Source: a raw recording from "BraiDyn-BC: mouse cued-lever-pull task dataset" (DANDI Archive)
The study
Water-restricted, head-fixed mice were imaged across the dorsal cortex over 15 sessions while learning to pull a lever with the right forelimb within 1 s of a tone and hold it for water. The collection links cortex-wide activity to movement and behavioural change.

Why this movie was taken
One excerpt of many, not chosen for its content; awake male VG1-GC#48 (VGluT1-Cre::Ai162, 186 days), training day 9. GCaMP6s in excitatory neurons reports population calcium, not single cells, through intact skull. Left panel: blue-excited fluorescence, fixed contrast. Right panel: blue minus violet dF/F against each pixel's 25th percentile in the clip, -3.7% (black) to +23.6% (white); some vessel signal remains. Olfactory bulbs top, visual cortex bottom, left hemisphere left. 199 frames, 0-59.4 s, 0.3 s each (9 raw frames averaged), so faster events blur. Spatial scale not recorded. Tones (0.2 s): too short a pull, 23.7 s; missed, 3.8, 8.2, 12.4, 17.0, 27.9, 32.8, 41.0, 45.5, 50.3, 55.1 s. No water given. Pulls: 18.5, 19.8, 23.9-24.0, 37.2 s. Licks: 9.1, 23.9-24.2, 41.2, 50.9 s. Load-sensor movement exceeded session average in 8-10, 24-26, 40-44 and 50-52 s bins.

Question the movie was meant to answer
Does cortical activity change over this minute, where and when, and does any change relate to tones, pulls, licks or body movement?

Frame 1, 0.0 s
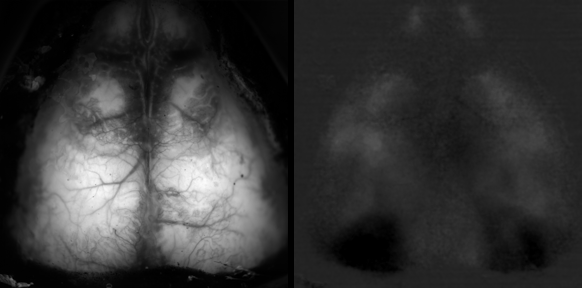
The dorsal cortex here is a sheet of linked areas: frontal and motor cortex plan and drive movement, somatosensory cortex behind and lateral to them receives touch and limb feedback, retrosplenial cortex lies along the posterior midline, and visual cortex lies at the back. Excitatory neurons in these areas excite one another locally, across long-range connections and through the callosum, so activity often rises in matching areas of both hemispheres. When they fire, calcium enters and GCaMP6s brightens, then fades over about a second or more, so each pixel reports the smoothed, pooled activity of many cells and their processes. The experiment asks whether this activity follows tones, lever pulls, licking or body movement, or varies by itself.

Before the first tone, with no pull or lick logged, the cortex is mostly near its own low baseline. Activity is slightly raised in both frontolateral regions and in a left patch probably within forelimb somatosensory or adjacent motor cortex, and faintly in the olfactory bulbs. Visual cortex is below baseline on both sides, more extensively on the left, suggesting a quiet phase of its excitatory population, though residual blood-volume signal could contribute. The uneven raw fluorescence mainly reflects expression, illumination, skull and vessels rather than activity.

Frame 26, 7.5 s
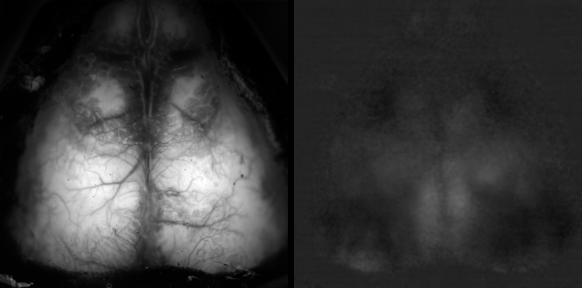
The cortex is cycling through spontaneous, mostly bilateral activity patterns that replace one another within about half a second. At 1.2 s, frontal motor, lateral and retrosplenial populations rise together in both hemispheres, while a medial parietal or somatosensory territory on each side stays low. Right visual cortex then dominates at 2.1-2.4 s, at about 12-13% against 1-2% on the left. At 2.7 s the frontal and retrosplenial pattern returns more strongly, at about 15% and 11%. By 3.6 s most of the cortex is quiet, though the olfactory bulbs have brightened, perhaps with sniffing.

The tone at 3.8 s goes unanswered, and the cortex stays low until a modest somatosensory and posterior rise of about 5% at 4.8 s. At 5.7 s visual cortex surges on both sides to about 14%, with retrosplenial cortex near 10%, then falls below baseline by 6.6 s. This peak comes almost 2 s after the tone, past the time allowed for a pull, and right visual cortex was about as active before the tone, so a tone effect is not established. Now weak activity lies in retrosplenial cortex and a right somatosensory or parietal patch.

No pull, lick or above-average load movement was logged, so internal state, eye movements, whisking or small facial movements are plausible drivers. Symmetry probably reflects callosal coupling and shared thalamic or neuromodulatory input, but the right-sided visual activity shows that it is not obligatory.

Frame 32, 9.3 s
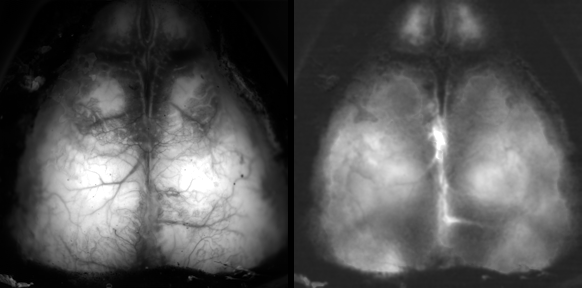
The cortex moves from weak, local activity into a broad bilateral activation, probably an arousal-and-movement episode. Retrosplenial activity fades as matching patches, probably limb or trunk somatosensory cortex, rise in both hemispheres at 7.8 s and strengthen by 8.1 s. Because this starts before the 8.2 s tone, the tone cannot have triggered its onset, though it may have added to the later spread. Lateral and posterior, probably visual, populations join by 8.4-8.7 s, and the olfactory bulbs brighten, consistent with sniffing. By 9.3 s most of the cortex is raised, with medial frontal cortex lagging.

The mouse makes no pull but licks at 9.1 s, after the spread is under way, and load movement is high in the 8-10 s bin. Limb feedback, motor commands and neuromodulatory arousal could all contribute; the coarse bin cannot order them.

The sharp midline signal and its side branch follow the sagittal sinus and a draining vein. They flash at 9.0-9.3 s, with the lick, so they probably reflect a blood shift or brain motion. The somatosensory patches had already reached about 11-13% by 8.7 s, so whatever lights the sinus does not explain the activation.

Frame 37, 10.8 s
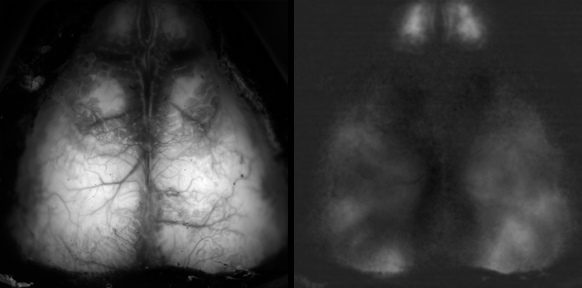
The broad activation peaks and then collapses across most of the cortex within about a second, so the cortex does not stay in a high-activity state. At 9.6 s the probable somatosensory and parietal populations are strongly active in both hemispheres, with frontal motor cortex also raised. By 9.9 s matching posterolateral patches, probably higher visual or adjoining temporal cortex, become prominent as the somatosensory areas weaken. Frontal cortex falls first, nearly to baseline by 10.5 s; posterolateral and visual populations last longer, and at 10.8 s a right visual patch stands out.

The decline follows the lick and the probable end of a movement bout, so reduced limb feedback and motor drive, with local inhibition, could explain it, as GCaMP6s clears calcium with a lag. The olfactory bulbs peak at 10.2 s, about 0.6 s after somatosensory cortex, and are still bright at 10.8 s. Sniffing that outlasts the movement could drive them, since bulb output neurons follow breathing even without an odour (PMC3610170), although slower calcium clearance is also possible.

The sinus signal vanishes within about 0.3 s while the brain hardly shifts sideways, so vertical brain motion or a brief squeeze of the sinus is likelier than a slow blood-volume change.

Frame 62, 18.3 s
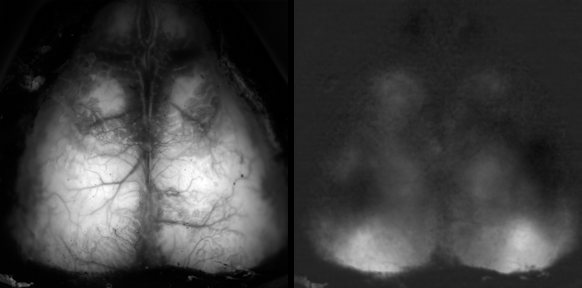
The cortex now alternates between quiet periods and brief activation of either frontal or posterior and midline areas. Frontolateral and lateral somatosensory populations rise by only 3-4% around the missed 12.4 s tone, starting just before it, and activity is low almost everywhere by 13.5 s. The olfactory bulbs make a small peak about 0.6 s after this rise, again trailing the cortex. By 14.4 s visual cortex is strongly active in both hemispheres, together with retrosplenial and medial frontal cortex, while lateral somatosensory cortex stays low. The sharp front border of the visual activity suggests recruitment of connected areas rather than a uniform arousal wave. Fine vessel and skull-edge relief suggests slight motion, but this cannot explain the area-shaped signal.

Visual cortex is back at baseline by 15.0 s. Frontal motor and lateral somatosensory cortex then climb together on both sides to about 6-7% at 16.8 s, before the missed 17.0 s tone, and drop by 17.1 s with no logged movement. From 17.4-17.7 s visual cortex rises again, and it stays strongly active at 18.3 s, with weaker medial parietal and frontal activity. This begins almost a second before the 18.5 s pull, but because a similar visual event occurred without a pull, it is not pull-specific. The two visual events begin roughly 1.5 s and 0.5 s after tones, so spontaneous state changes, eye movements or whisking are plausible.

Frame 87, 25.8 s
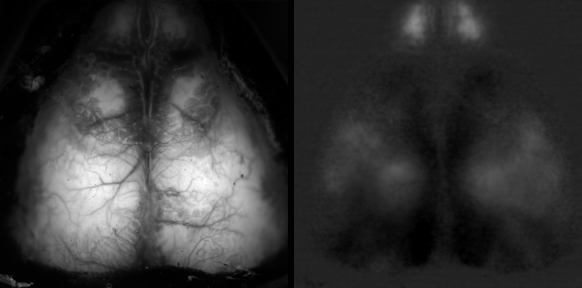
The cortex twice shifts from a visual to a somatosensory pattern around lever movements. With the 18.5 s pull, matching probable limb or trunk somatosensory patches jump from about 4% to 12% by 18.9 s, frontal motor cortex rises, and the continuing visual activity peaks near 20%, so much of the cortex is briefly active. The 19.8 s pull accompanies a weaker frontolateral and somatosensory rise. By 20.4-20.7 s the right patch is far stronger, whereas right-forelimb feedback should favour the left, so posture or other body movement probably contributes. Frontal motor cortex rises at 21.0 and 21.6 s, to about 9%, with no logged movement, and activity is low at 22.2 s.

Visual and retrosplenial populations peak at 23.1 s and are fading when the 23.7 s tone sounds, so the tone did not start that state. With the pull and licks, somatosensory cortex rises from 24.0 s to about 15% at 24.6 s on both sides. Frontal motor cortex joins at about 7% and falls first, by 25.2 s. This fits limb and orofacial movement with arousal, but the clustered events cannot be separated. The sagittal sinus flashes at 24.0-24.3 s, as with the earlier lick, before the somatosensory peak. By 25.8 s only weak somatosensory activity remains; the olfactory bulbs, which peaked about 0.3 s after somatosensory cortex, stay bright, perhaps from sniffing.

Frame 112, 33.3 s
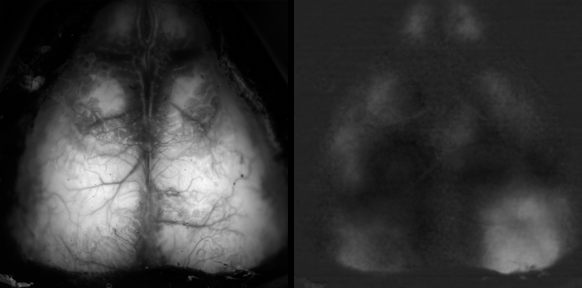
The cortex keeps alternating between visual, frontal and somatosensory activation with no pull, lick or above-average load movement logged, so this alternation does not require lever movement. Visual and retrosplenial populations begin to rise by 27.0 s, before the missed 27.9 s tone, with the left visual side leading at 27.6 s. By 28.2 s visual cortex is strongly active on both sides, at about 17%, with frontal and retrosplenial cortex raised. The tone could have amplified this but did not start it.

By 28.8-29.1 s this activity has collapsed. Frontal motor cortex then rises to about 6-7% at 29.7 s, followed by matching somatosensory patches at 30.3 s, a front-to-somatosensory order without logged movement. At 31.2 s left visual cortex reaches about 15% against 6% on the right, reversing the right bias of 2.4 s. Somatosensory or parietal patches follow at 32.1 s, and the olfactory bulbs peak at 32.4 s, perhaps with unlogged sniffing and whisking.

At 33.3 s, after the missed 32.8 s tone, visual cortex is active mainly on the right. The leading hemisphere has therefore switched within about two seconds, so it is not fixed, and callosal coupling does not enforce symmetry. Unequal visual input, eye movements or local spontaneous activity are plausible, and a consistent tone response remains unsupported.

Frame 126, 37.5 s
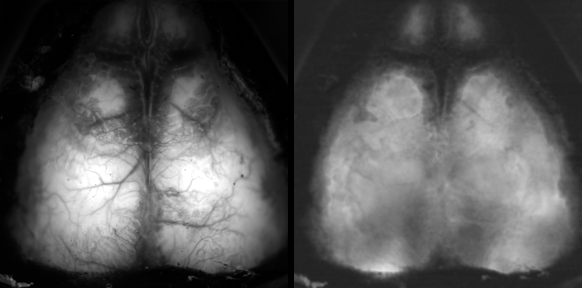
The cortex moves from a strong one-sided visual event through small, shifting activity into almost cortex-wide activation around the untoned 37.2 s pull. Right visual cortex peaks at 33.6 s, at about 17% against 5% on the left, while both frontal motor areas rise to 4-5%; all this fades by 34.5 s, and only small matching visual patches remain at 34.8 s. By 35.4 s the left visual cortex is active and the right is below baseline, while somatosensory patches rise on both sides, so the leading side switches again.

Posterior visual cortex is active on both sides at 36.9 s, before the pull, while frontolateral cortex is low. At 37.2 s frontal motor cortex is already at 8-10%, near its peak, while the medial somatosensory patches have reached only about 5%. By 37.5 s these and the lateral areas have surged to about 13-14%, with medial visual or parietal territory lagging. Frontal cortex therefore leads by about 0.3 s, as expected if motor commands precede limb feedback, though arousal could add to both. The 18.5 s pull was also followed by a broad surge, but the 19.8 s pull only by a weaker one, so a pull is often accompanied by activation without setting its size. Load movement in this bin only matched the session average. Sideways brain shift is too small to account for the rise.

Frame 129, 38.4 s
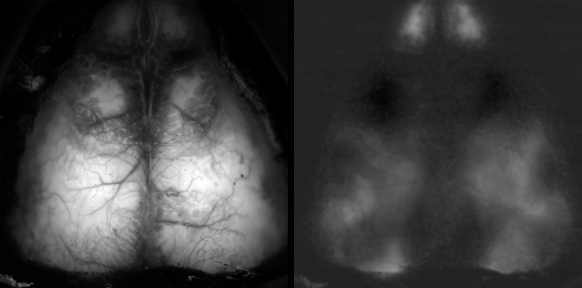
The burst around the pull ends from front to back. Frontal motor cortex falls first, by about half within 0.3 s at 37.8 s, while probable limb or trunk somatosensory and parietal patches stay strongly active in both hemispheres. By 38.1 s those patches are fading too, together with posterolateral areas, and a strip of posterior visual cortex persists. The same front-first order followed the peaks at 9.6, 18.9 and 24.6 s, so it recurs with and without a pull. Motor drive may end before limb or body feedback does. Sideways brain shift is too small to produce this order.

At 38.4 s matching frontolateral motor patches dip below their own baseline, suggesting withdrawn excitation or local inhibition, although a delayed blood-volume rise could contribute. The right somatosensory patch outlasts and exceeds the left, again arguing against right-forelimb feedback alone. The olfactory bulbs rise as the cortex falls, reaching their peak at 37.8-38.1 s, slightly after somatosensory cortex, perhaps with sniffing. No tone, lick or further pull marks this decline.

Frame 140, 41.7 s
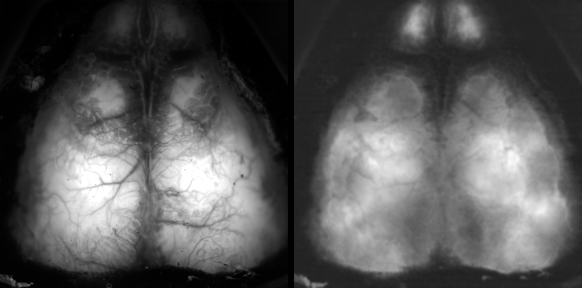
The cortex falls into a quiet state, then switches within about half a second into one of its strongest bilateral activations so far. The earlier decline runs on: by 39.0 s left lateral and visual patches stand out, then a right lateral patch with faint retrosplenial strips at 39.3-39.6 s. By 40.2 s medial somatosensory and parietal populations are below baseline on both sides, through withdrawn excitation or perhaps delayed blood-volume rise.

At 40.5 s activity is still low, but in the 40.8 s frame somatosensory cortex is already at 6-7% on both sides and the olfactory bulbs are rising. Most of that frame precedes the 41.0 s tone and all of it precedes the 41.2 s lick, so neither probably started the surge, though either could have amplified it. By 41.7 s the somatosensory patches reach about 18%, with retrosplenial and medial visual cortex lagging, and the bulbs brighten further, consistent with sniffing.

No pull occurs, but load movement is high in this bin, as in the 8-10 s episode, which also began before its tone. Tones without licks or above-average movement lacked such a somatosensory surge, favouring movement and arousal as the driver. The sinus signal flashes at 41.1-41.4 s, with the lick, and disappears while the somatosensory patches are still rising, so it does not account for them.

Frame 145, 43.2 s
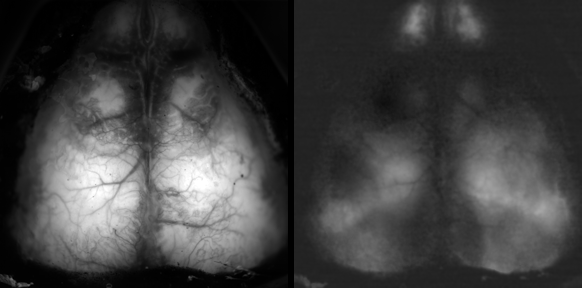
The cortical activation peaks and then withdraws from front to back, repeating the order seen after every earlier somatosensory surge. At 42.0 s the probable somatosensory populations are still strong, and matching posterolateral patches, probably higher visual or adjoining temporal cortex, surge on both sides to at least 20%, more on the right. Frontal motor cortex is falling by 42.3 s and near baseline by 42.6 s, with a left frontolateral dip below baseline by 42.9 s. The posterolateral and medial somatosensory or parietal patches outlast it and still hold about half their peak activity at 43.2 s, at roughly 8-11%.

The late posterolateral surge repeats the 9.9 s event. Both follow a lick by about 0.8 s but follow tones by different intervals, fitting a movement-linked sequence better than an auditory response, though two cases are few. Frontal drive may stop while body or whisker feedback and recurrent excitation continue. Both lateral cortices fall close to baseline, the left a little further, so any asymmetry of posture or whisking is slight. The olfactory bulbs peak with the cortex at 42.0 s and decline slowly, perhaps as sniffing eases.

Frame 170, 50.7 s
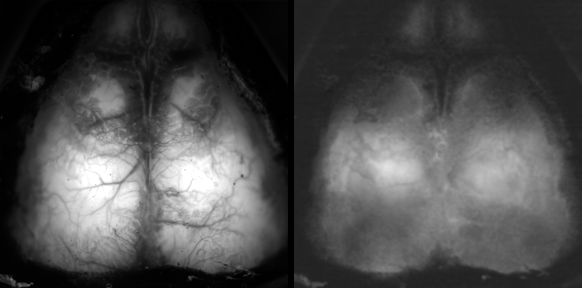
The movement episode rebounds once before the cortex settles, passes through a frontal and then a visual phase, and enters another bilateral somatosensory activation. At 43.8 s somatosensory, posterolateral and visual populations rise again to about 13-15% on both sides while frontal cortex stays near baseline. No new tone or lick occurs, but load movement is still high, so continuing body movement is a likely driver. By 45.6 s, somatosensory, parietal and retrosplenial populations are near or below baseline while both frontal motor areas stand out. Frontal activity had reached about 6% by 44.7 s, so the 45.5 s tone did not start it. The olfactory bulbs go dark, perhaps as sniffing stops.

Retrosplenial cortex joins by 46.8-47.1 s and visual cortex by 48.3 s. Left visual cortex is strongest at 49.2 s, at about 17% against 7%, another switch of the leading side, and the right nearly matches it by 49.8 s.

By 50.7 s visual activity has fallen and somatosensory patches surge. They had climbed slowly to about 8-9% by 50.1 s, before the 50.3 s tone, but jump to about 13-17% only after it, so the tone may have triggered or amplified the movement. The lick (50.9 s) and high load bin again favour movement and arousal. The left patch is stronger without a pull, so side bias varies between episodes and cannot identify forelimb use.

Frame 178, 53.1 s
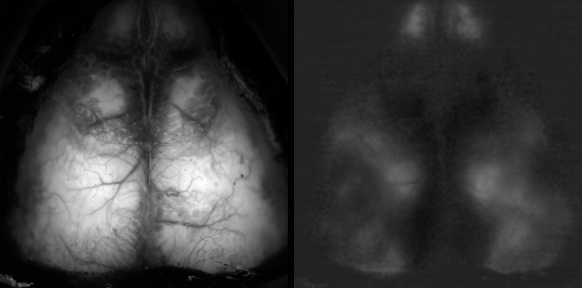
The movement-linked activation peaks, then withdraws from the front and midline, as after the earlier surges. The sinus flashes at 51.0 s, just after the 50.9 s lick, while somatosensory populations peak at 51.3 s, at about 16-19% on both sides, when the flash has gone, so it does not explain their peak. By 51.6 s medial frontal and retrosplenial cortex have dropped, and frontal motor patches are slightly below baseline by 52.8 s, through withdrawn excitation or perhaps delayed blood-volume rise.

A posterolateral band stands out at 51.6-51.9 s, mainly on the right. This is the third such event within about a second of a lick, but posterolateral areas were also strongly active with the 37.2 s pull, which had no lick. They therefore seem linked to a movement sequence rather than to licking itself.

Medial somatosensory or parietal patches barely decline from 52.2 to 52.8 s, suggesting continued firing rather than slow GCaMP6s decay alone. Visual cortex rises again on both sides at 52.8 s without a new tone or lick, then both fade by 53.1 s. The stronger side has moved from left to right within this episode, so lateral bias is dynamic. The olfactory bulbs peak at 51.6 s, shortly after somatosensory cortex, then dim, perhaps with a bout of sniffing.

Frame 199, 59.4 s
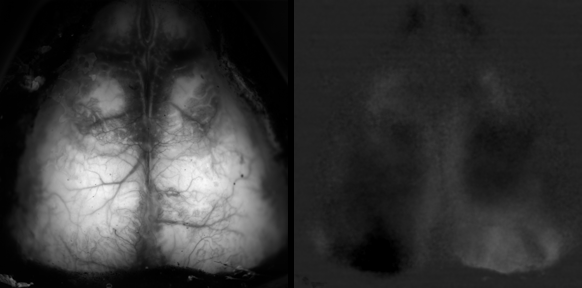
The cortex ends with two frontal surges and two strongly lopsided visual events, none with a pull, lick or above-average load movement. Visual cortex surges at 53.4 s, at about 22% on the right and 12% on the left, and has faded by 54.3 s. Frontal motor cortex begins to rise by 54.6-54.9 s, before the missed 55.1 s tone, and medial and retrosplenial populations join around it. By 56.4 s activation is broad and bilateral, strongest in frontal motor cortex at about 10% and weak posterolaterally. A tone-evoked or suppressed action plan could have added to this surge, and whisking or arousal could drive it.

By 57.3 s frontal cortex is below baseline while somatosensory patches persist, repeating the front-first withdrawal, and the olfactory bulbs brighten just after the somatosensory peak, perhaps with sniffing. Visual cortex is low on both sides at 58.2 s. At 58.8 s frontal motor cortex rises to about 12%, retrosplenial cortex to 8%, and right visual cortex to at least 23% against 5% on the left; by 59.4 s only a weak right visual remnant is left. This abrupt event, 3.7 s after the tone, shows that large frontal and visual activity needs neither a recent tone nor logged movement.

Over the minute, activity clearly changes: somatosensory surges above 10% come only with pulls, licks or high load, whereas frontal and visual surges often occur without them. Tone responses remain unproven.

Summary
Excitatory neurons of the dorsal cortex act as linked networks. Long-range, callosal and thalamic connections probably recruit matching areas on both sides, while arousal and movement set how widely activity spreads. GCaMP6s reports this pooled calcium with a lag.

The cortex began fairly quiet (0.0 s), then switched every second or so between visual-retrosplenial (5.7, 14.4, 23.1, 28.2 s), frontal (2.7, 16.8, 21.6, 46.5 s) and somatosensory patterns. Strong bilateral somatosensory surges peaked near 9.6, 18.9, 24.6, 37.5, 42.0, 43.8 and 51.3 s. After most of these, frontal motor cortex fell first while somatosensory and posterolateral populations stayed active, perhaps because body feedback and recurrent excitation outlast motor drive. Dips below baseline mean relative quiet, since baseline is each area's own low quartile; residual blood-volume signal may add to them. The minute ended with a frontal and right visual surge at 58.8 s. Sideways brain motion was too small to explain the surges, though vertical motion is not excluded and the sagittal sinus flashed with each licking episode.

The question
The movie answers this partly. Activity changes across nearly all visible cortex. Somatosensory activity follows body movement closely: its 2 s averages correlate with the load sensor (r about 0.9), while frontal activity hardly does (r about 0.2), and it exceeds 10% only around pulls, licks or high load. The 18.5 and 37.2 s pulls each accompanied a broad surge; the 19.8 s pull had a weaker one. All four licking episodes began within 1 s of a tone (8.2, 23.7, 41.0, 50.3 s) and came with high load and somatosensory surges, so tones may have prompted movement. However, two surges began before their tone, and the other seven tones had no such surge, so a direct tone response is unproven. Frontal and visual surges at 2.7, 5.7, 28.2, 53.4, 56.4 and 58.8 s had no logged behaviour.

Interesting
1. Frontal cortex withdrew about 0.3-0.6 s or more before medial somatosensory cortex after surges near 9.6, 18.9, 24.6, 37.5, 42, 51 and 56.4 s, and led it at the 37.2 s pull. This could mean motor drive precedes and ends before sensory feedback. Confidence is moderate for the order and low for the cause. Test by aligning many episodes to limb and face video at full frame rate, and by silencing frontal cortex.

2. The stronger visual hemisphere switched: right at 2.4 s, left at 31.2 s, right at 33.6 s, left at 35.4 and 49.2 s, right at 53.4 and 58.8 s. Unequal visual input, eye movement or local spontaneous activity could produce this. Confidence is high for the switching and low for the cause. Test with eye tracking in darkness and controlled light to each eye.

3. The olfactory bulbs rose and fell with somatosensory cortex, about 0.3 s later, and hardly with frontal cortex. Sniffing during movement could drive bulb excitatory cells, whose output follows breathing even without an odour (PMC3610170), or shared arousal could. Confidence is high for the coupling and low for sniffing. Test by recording respiration and blocking airflow through one nostril.

